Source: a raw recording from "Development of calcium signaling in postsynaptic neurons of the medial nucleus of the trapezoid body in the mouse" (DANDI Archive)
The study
The medial nucleus of the trapezoid body (MNTB) is an auditory brainstem relay of glycinergic neurons, each driven by a giant glutamatergic synapse, the calyx of Held. Calcium was imaged in slices from mice aged one day to three weeks, spanning hearing onset (about day 12), during receptor agonists or electrical stimulus trains, to ask how calcium signalling through these receptors changes with age.

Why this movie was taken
It is one recording of many, not chosen for what it shows. DHPG, an agonist of group I metabotropic glutamate receptors, was applied to a slice from a postnatal day 21 mouse (sex unknown); time and dose are not stored. Widefield GCaMP fluorescence, brighter as calcium rises. Left: fluorescence, fixed contrast, not bleach-corrected. Right: dF/F against the first 40 s, roughly bleach-corrected, lightly smoothed; dark grey no change, black -4.4%, white +13.1%. Motion is uncorrected: paired light and dark edges suggest tissue movement, slowly darkening cells may be bleaching, and horizontal bands or uniform shifts may be optical. 100 frames, every second raw frame, about 6 s apart, 0 to 594.9 s; pixels binned 4x4. Scale not recorded; view may be rotated or mirrored.

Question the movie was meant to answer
Does calcium in MNTB cells change during the DHPG recording at this age, and if so when and in which cells?

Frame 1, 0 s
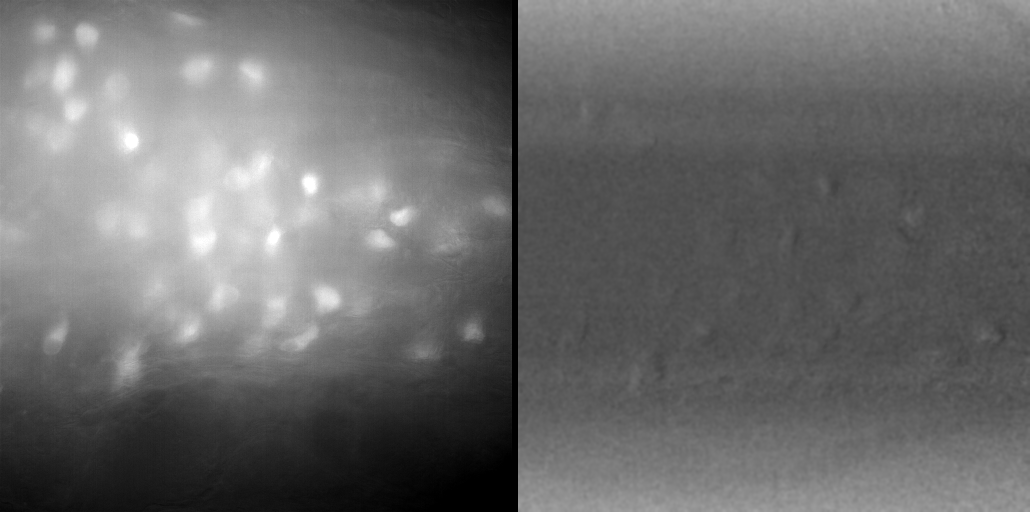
MNTB principal neurons are at rest here, before any recognisable calcium response. These round, glycinergic cells each normally receive one calyx of Held, whose glutamate drives fast AMPA-receptor spikes that the neuron relays as precisely timed inhibition to other auditory nuclei. DHPG bypasses the calyx's fast transmission and activates group I metabotropic receptors, mGluR1 and mGluR5. In other neurons these couple through Gq and phospholipase C to IP3, which releases calcium from the endoplasmic reticulum, and they can also open cation channels that depolarise the cell and admit calcium. At day 21, about nine days after hearing onset, the question is how much of that pathway still raises calcium.

Several dozen GCaMP-expressing somata lie scattered through the slice, some sharp and others blurred by depth, with fine fibre-like streaks along the nucleus's lower edge that are probably trapezoid body axons. Their unequal brightness may reflect indicator expression, focal depth or resting calcium, so it does not identify active cells. In dF/F no soma fills with signal; a few show only paired light and dark edges, the mark of slight tissue shift, and the broad bands cross cells and cell-poor tissue alike, so they are optical rather than calcium.

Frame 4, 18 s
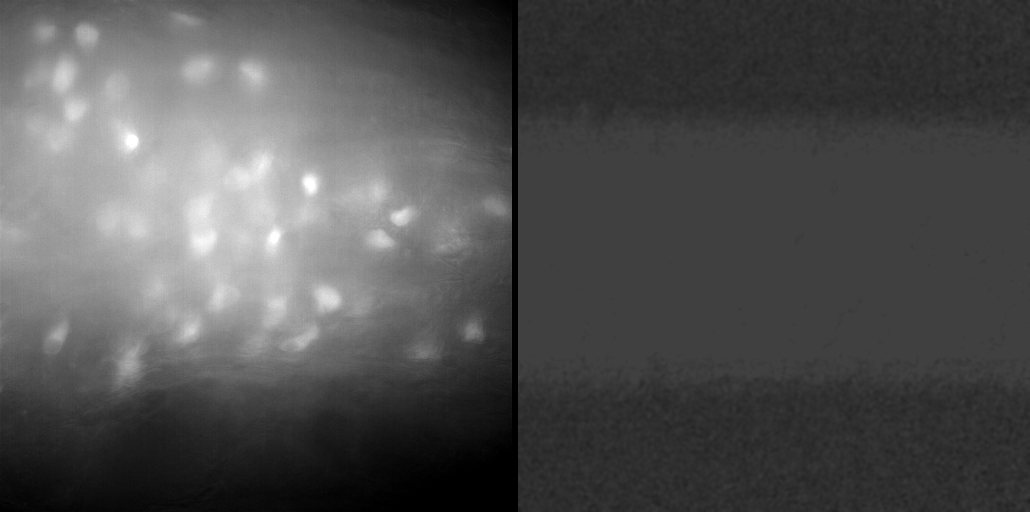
The MNTB neurons remain quiet, with no soma showing a calcium rise over these 18 s. In dF/F no cell body fills with signal, and in raw fluorescence the same somata keep nearly the same brightness. The paired edges around a few cells fade as the tissue settles into its reference position. The upper and lower bands go from lighter to darker across cells and cell-poor tissue alike, so they still do not report calcium.

This quiet fits what is known of mature MNTB neurons in slices: cut off from the cochlea, they receive little calyx drive, and low-threshold potassium currents hold them near rest. Probably little calcium enters through voltage-gated channels, though single spikes could be missed at this sampling. The evidence is limited, because these frames help define the 40 s reference, which largely explains the almost featureless centre at 18 s. Nothing here tells us whether DHPG has arrived.

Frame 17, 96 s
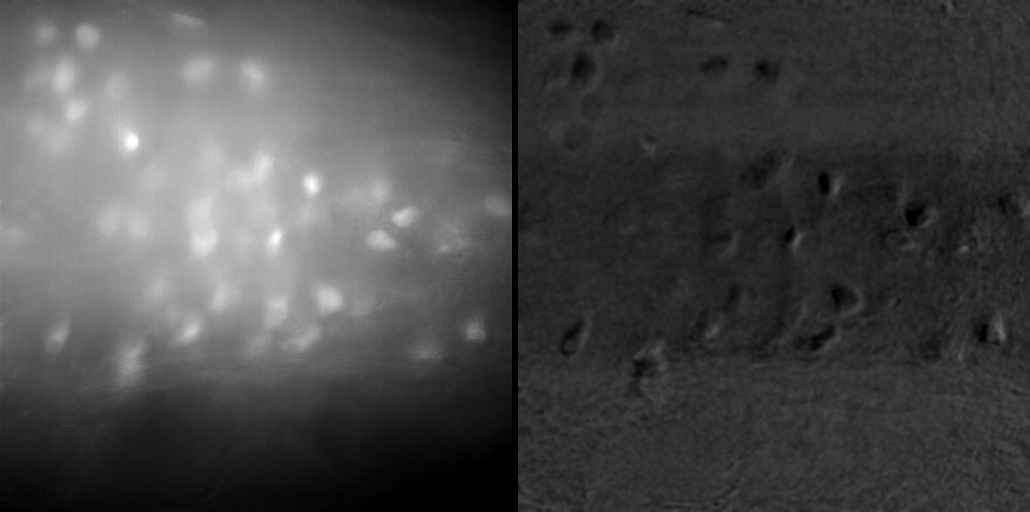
The MNTB neurons still show no convincing calcium rise by 96 s. An IP3-driven release or a depolarisation strong enough to open calcium channels should brighten a whole soma, yet none fills with a lasting positive dF/F signal. Instead, many somata gain a dark side and a light opposite side, aligned similarly from cell to cell. The slice is therefore moving beneath the optics, and my earlier suggestion that it was settling was premature.

The shift builds gradually from about 30 s, jumps at 78 to 84 s and largely relaxes by 96 s; whether the jump marks DHPG arriving is a guess. Separately, the cell-poor tissue and upper margin flip abruptly, light at 36 and 66 s and dark at 72 and 90 s, by several percent within one step. Neurons or glia would not load and clear calcium together, most strongly where cells are fewest, so these flips are optical and do not follow the movement. Several upper somata look darker throughout at 96 s, more likely from defocus or bleaching than from falling calcium. A rise of a few percent could be hidden, so the silence could mean weak mGluR coupling at this age or simply no agonist yet.

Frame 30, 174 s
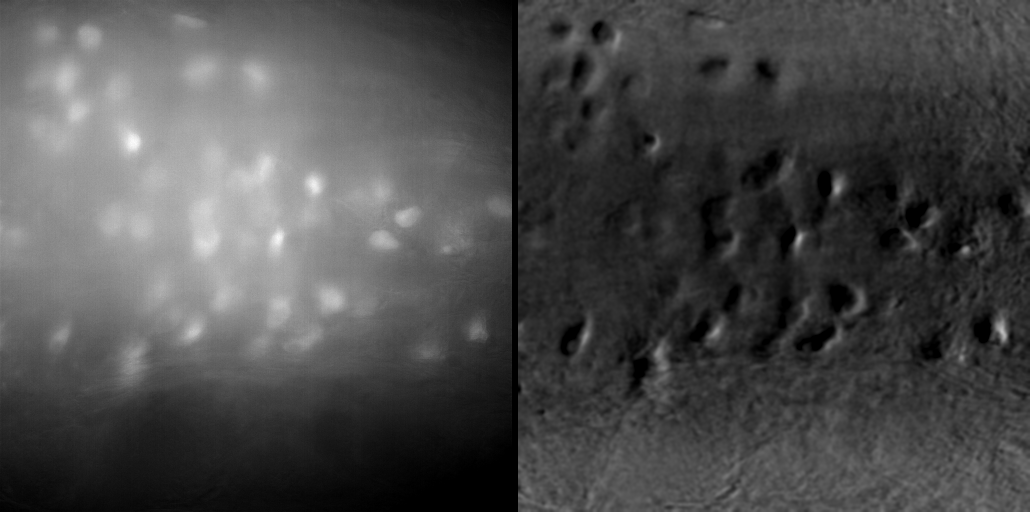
The MNTB neurons show no clear calcium response to DHPG by 174 s, but a few brighten briefly from about 100 s. Between 102 and 120 s one soma at the nucleus's lower edge gains about 4% over its surroundings, and a small bright spot appears in the cluster of somata at one end of the nucleus; much of this fades by 150 s. The timing would suit a receptor-driven rise. However, the lower-edge cell also becomes sharper, while the upper somata lose 1 to 2% at the same time and partly recover as it fades. Slow movement in depth, carrying some cells into focus and others out, explains this reciprocal pattern better, although a faint shared rise below about half a percent is not excluded.

Elsewhere the lightening forms narrow crescents, each paired with a dark patch on the opposite side and facing the same way across the nucleus. The sideways drift resumes after about 114 s, strengthens to about 162 s and eases only slightly by 174 s.

The nucleus also darkens slowly, most by about 160 s. Bleaching that runs faster at first than a straight-line correction probably explains this better than a fall in calcium, because resting neurons usually have little calcium to lose. Weak receptor coupling at day 21 and agonist that has not yet arrived both remain possible.

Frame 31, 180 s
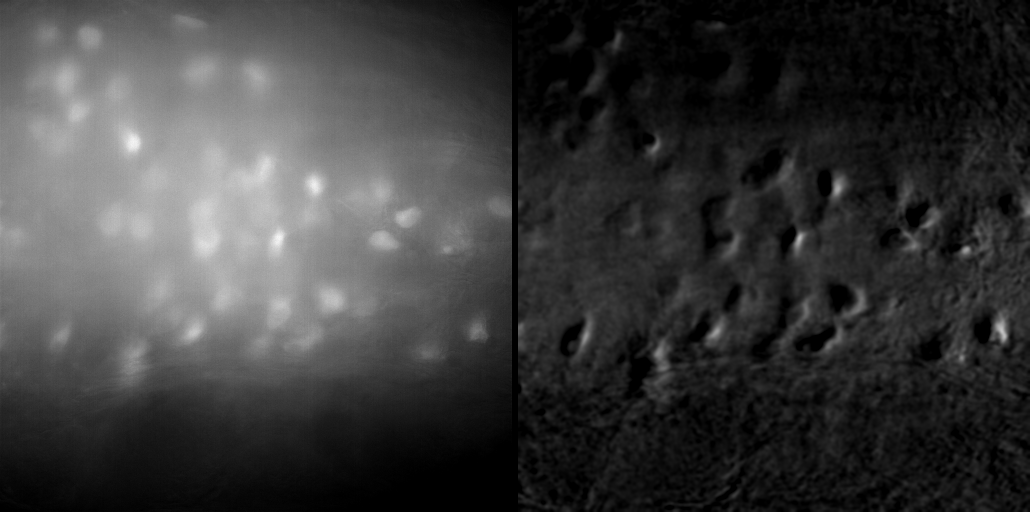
The MNTB neurons did not visibly change their calcium over these 6 s. Each soma keeps the dark side and light crescent it had at 174 s, in the same place and at about the same strength, so the tissue is holding its shifted position and no cell fills with signal.

What changes is the background: the cell-poor tissue below the nucleus and the band across the upper somata darken together by about 4%, while the middle of the nucleus lightens only slightly. Neurons and neuropil releasing or clearing calcium would not follow broad horizontal bands that ignore where cells lie, so this is almost certainly an illumination or camera fluctuation, like the flips before 96 s. Because the nucleus barely takes part, the flicker explains the changing light of its surroundings but not the slower darkening of the nucleus itself, for which bleaching remains the better explanation.

Whether DHPG has reached the slice remains unknown; any mGluR response would have to be smaller than these shifts.

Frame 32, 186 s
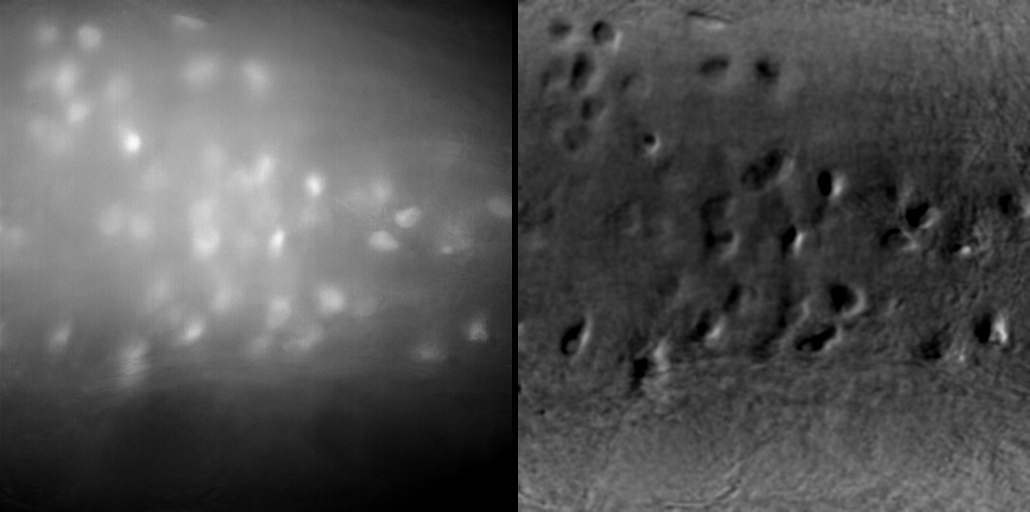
The MNTB neurons remain without a visible calcium response to DHPG from 180 to 186 s. Receptor-driven store release or calcium entry should brighten somata above their surroundings, yet the cells keep the same paired dark sides and light crescents, so the slice is still holding its shifted position.

The cell-poor tissue below and the upper margin swing back to lighter, while the middle of the nucleus changes little. A diffuse calcium rise in neuropil or glia is unlikely, since the swing is largest where raw fluorescence is dimmest and reverses the previous 6 s. A small change in stray light or camera offset would do this, because it is a larger fraction of a weak baseline. This supports the flicker reading at 180 s.

Several upper somata again stand out as darker than the tissue around them, as at 96 s. Defocus, displacement or bleaching probably explains this better than falling calcium.

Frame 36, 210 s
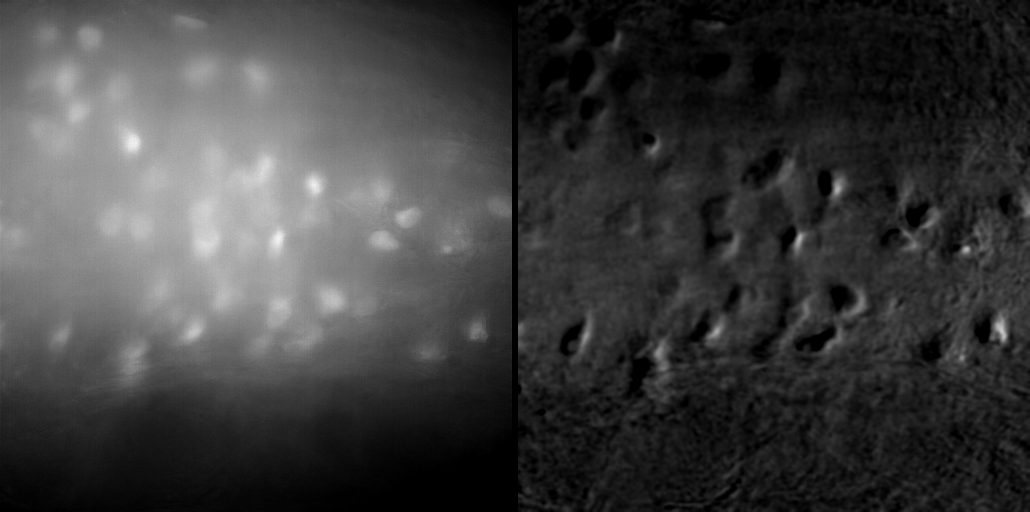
The MNTB neurons still show no calcium response to DHPG by 210 s. Each soma keeps a dark side and light crescent; these weaken by about a quarter near 198 s and return by 210 s, in step across the nucleus. Store release in single neurons would not make both the dark and the light sides shrink and regrow together, so the slice briefly slipped part of the way back before resuming its shifted position. The small bright spot in the end cluster of somata is nearly steady, and is more likely a displaced process or cell edge than a local calcium release.

The cell-poor tissue and the upper margin lighten slightly to 198 s, then darken sharply by 210 s, while mid-nucleus changes much less. Neurons clearing calcium would not produce this, since the drop is largest where there are few cells and little fluorescence; it fits the offset or stray-light fluctuation proposed at 186 s. The upper somata sink with their surroundings but stay darker than them, so their deficit is sustained, probably from defocus, displacement or bleaching.

If DHPG is already present, any somatic mGluR signal is too small to rise above these artefacts; its arrival remains unconfirmed.

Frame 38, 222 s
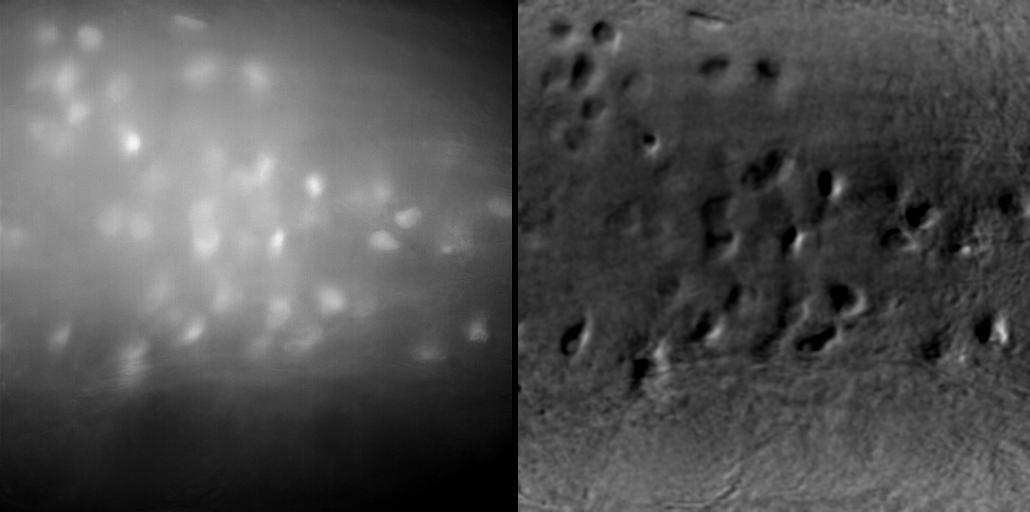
The MNTB neurons still show no calcium response to DHPG from 210 to 222 s. Store release or calcium entry should brighten whole somata, but each cell keeps its paired dark side and light crescent unchanged, so the slice is holding its shifted position. The small bright spot in the end cluster of somata does not grow either.

The cell-poor tissue and upper margin stay dark to 216 s, then lighten abruptly by 222 s, while mid-nucleus rises less. Neuropil or glia could in principle respond diffusely to DHPG, but this swing again follows the dimmest tissue and mostly undoes the drop by 210 s, so the offset or stray-light explanation still fits better.

The upper somata lighten with their surroundings yet remain darker than them. Their deficit therefore persists through both phases of the flicker, consistent with defocus, displacement or bleaching rather than new calcium signalling. Weak coupling and absent agonist remain indistinguishable.

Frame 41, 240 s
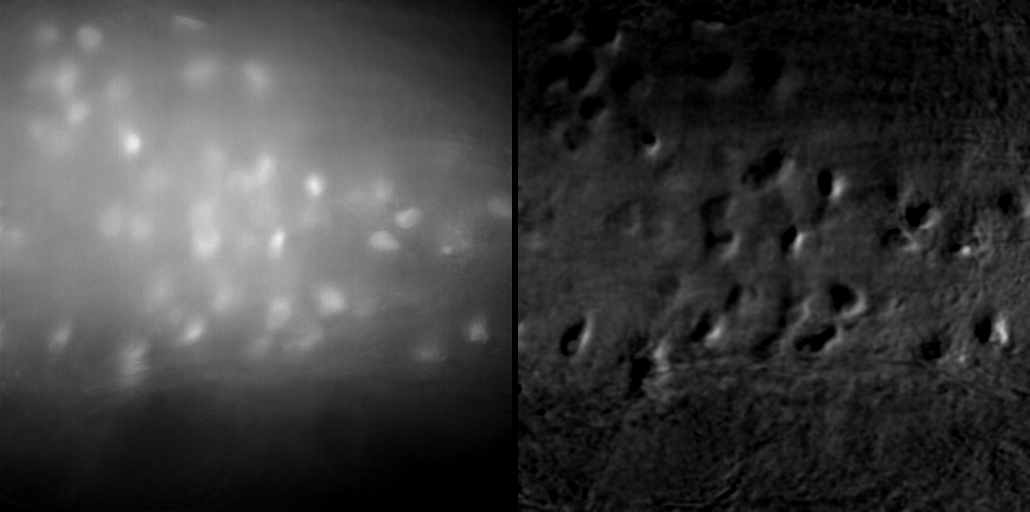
The MNTB neurons still show no calcium response to DHPG from 222 to 240 s. Each soma keeps the same dark side and light crescent, neither filling with signal nor growing, and the small bright spot in the end cluster of somata stays steady, so the slice is holding its shifted position.

The only change is abrupt: the tissue looks stable to 234 s, then by 240 s the cell-poor tissue and upper margin darken strongly while mid-nucleus changes little. Cells clearing calcium would not fall together where there are few of them, so this is another swing of the offset or stray-light fluctuation, at least as large as the drop by 210 s. The upper somata now look almost black, but their surroundings sank too, so this is no new fall in their calcium.

Across mid-nucleus, where the flicker is weakest, a large, synchronous somatic rise would probably have shown. Smaller mGluR signals, or agonist not yet arrived, remain possible.

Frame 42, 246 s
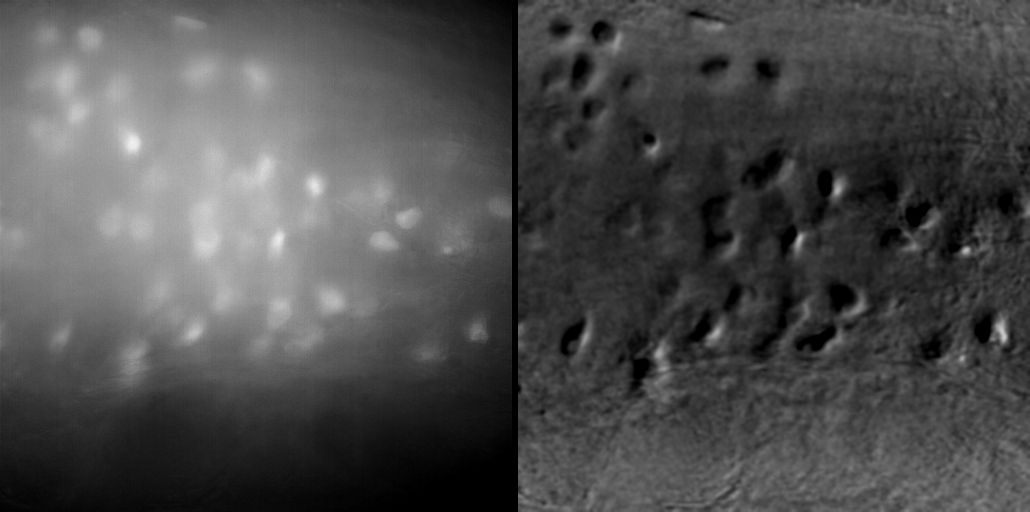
The MNTB neurons still show no calcium response to DHPG from 240 to 246 s. Store release or calcium entry would brighten whole somata, but each cell keeps the same dark side and light crescent, and the small bright spot in the end cluster of somata is unchanged, so the slice is holding its shifted position.

The cell-poor tissue and upper margin swing back to lighter within one 6 s step, while the middle of the nucleus stays level or darkens slightly. A glial or neuropil calcium wave would not reverse so quickly, or favour the dimmest tissue, so this is the same optical fluctuation. The slight opposite change mid-nucleus, also seen at 180 s, suggests that uneven illumination or the bleach correction contributes alongside stray light or offset.

The upper somata stand out again as dark bodies because their surroundings recovered more than they did; their persistent deficit still fits defocus, displacement or bleaching. Whether DHPG is present remains unknown.

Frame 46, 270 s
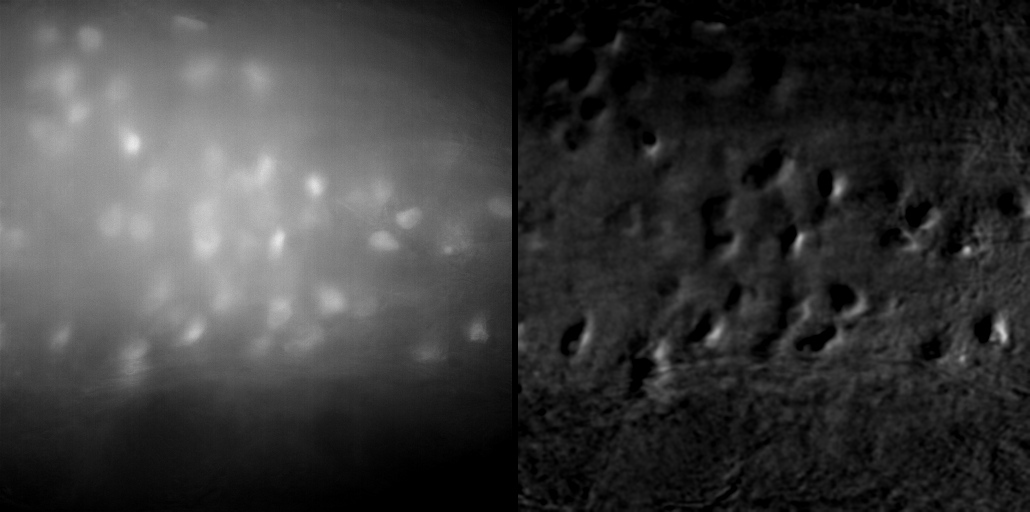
The MNTB neurons still show no calcium response to DHPG by 270 s. The optical background is steady from 246 to 264 s, giving a cleaner look at the cells: a store-release transient or sustained calcium entry beginning then should have lifted whole somata, yet each keeps the same dark side and light crescent, apart from a momentary weakening of all of them near 258 s. The small bright spot in the end cluster of somata is also little changed, so the slice holds its shifted position.

At 270 s the cell-poor tissue and upper margin darken abruptly, while mid-nucleus dims only slightly. Similar drops appeared at 180, 210 and 240 s, so they recur about every 30 s. Glial or neuronal calcium can oscillate on this timescale, but such signals should follow cells rather than the dimmest tissue. The regularity points instead to equipment, such as the lamp, camera or perfusion level, possibly a faster cycle aliased by 6 s sampling. Weak coupling at day 21 and absent agonist remain indistinguishable.

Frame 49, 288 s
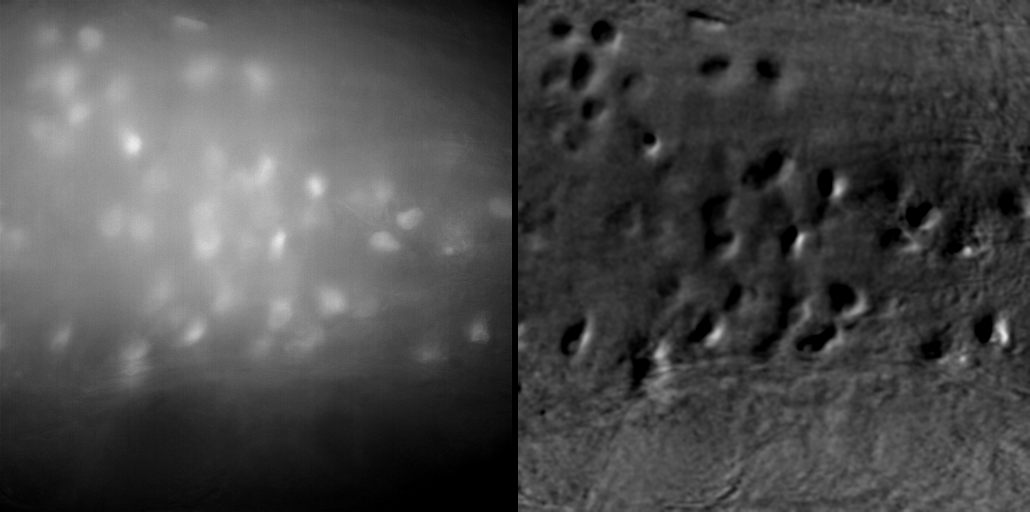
The MNTB neurons still show no calcium response to DHPG from 270 to 288 s. The tissue flips between two optical states, dark at 270 and 282 s and lighter at 276 and 288 s, so like can be compared with like. Within each pair no soma fills with signal, and the dark upper cell bodies match. The paired dark sides and light crescents strengthen together by about 15% across the nucleus, and the bright margin of one lower-edge soma and the small bright spot in the end cluster gain slightly with them. Store release or calcium entry outlasting a single frame should have filled whole somata, so this common strengthening is renewed slow drift and any calcium change was small or confined to a few hidden cells.

The dark phase returned after only 12 s, so the roughly 30 s rhythm I described at 270 s does not hold. Such full, repeated reversals, strongest in dim, cell-poor tissue, make a glial or neuropil calcium oscillation still less likely than an optical fluctuation. Whether DHPG is present remains unknown.

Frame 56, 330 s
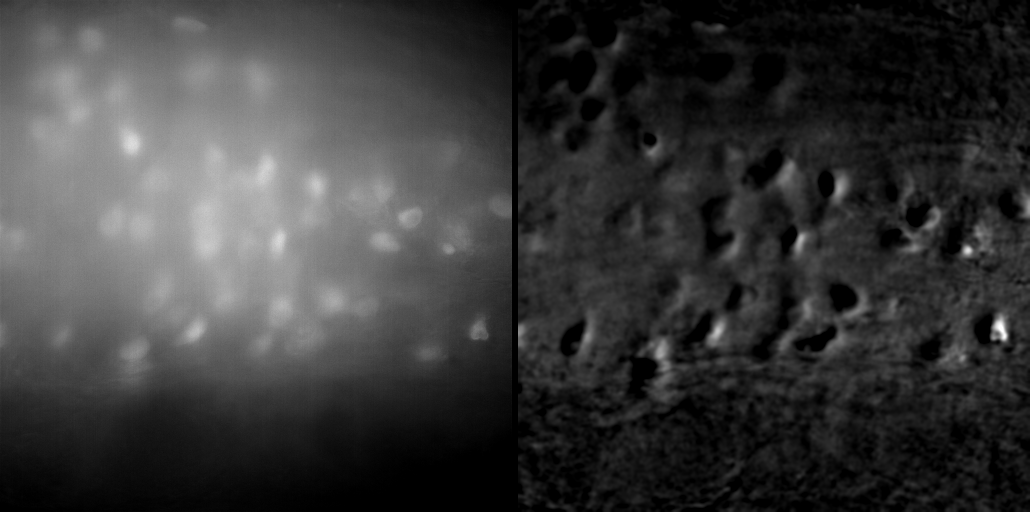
The MNTB neurons still show no clear calcium response to DHPG by 330 s, although the nucleus is no longer static. Along the lower edge, one soma's light crescent becomes a brighter, broader wedge from about 300 s, the cell gaining about 3.5% over its surroundings, and stays so through the optical swings. The small bright spot in the end cluster strengthens with it, and a faint grainy patch lightens beside a dim soma next to the wedge cell. A local calcium rise is possible, but over the same half minute the upper somata and several mid-nucleus cells lose 2 to 4%. The wedge cell also keeps its dark side and looks sharper and more angular in raw fluorescence. Receptor activation would not dim some neurons as it brightens others in step, and the same two groups changed the same way near 110 s. Drift in depth, bringing some cells into focus and others out, therefore explains this better.

At 330 s the cell-poor tissue and upper margin darken abruptly, by about as much as in earlier swings, while mid-nucleus dims slightly. This is again optical. The larger dark upper somata partly reflect it, so they do not show calcium falling.

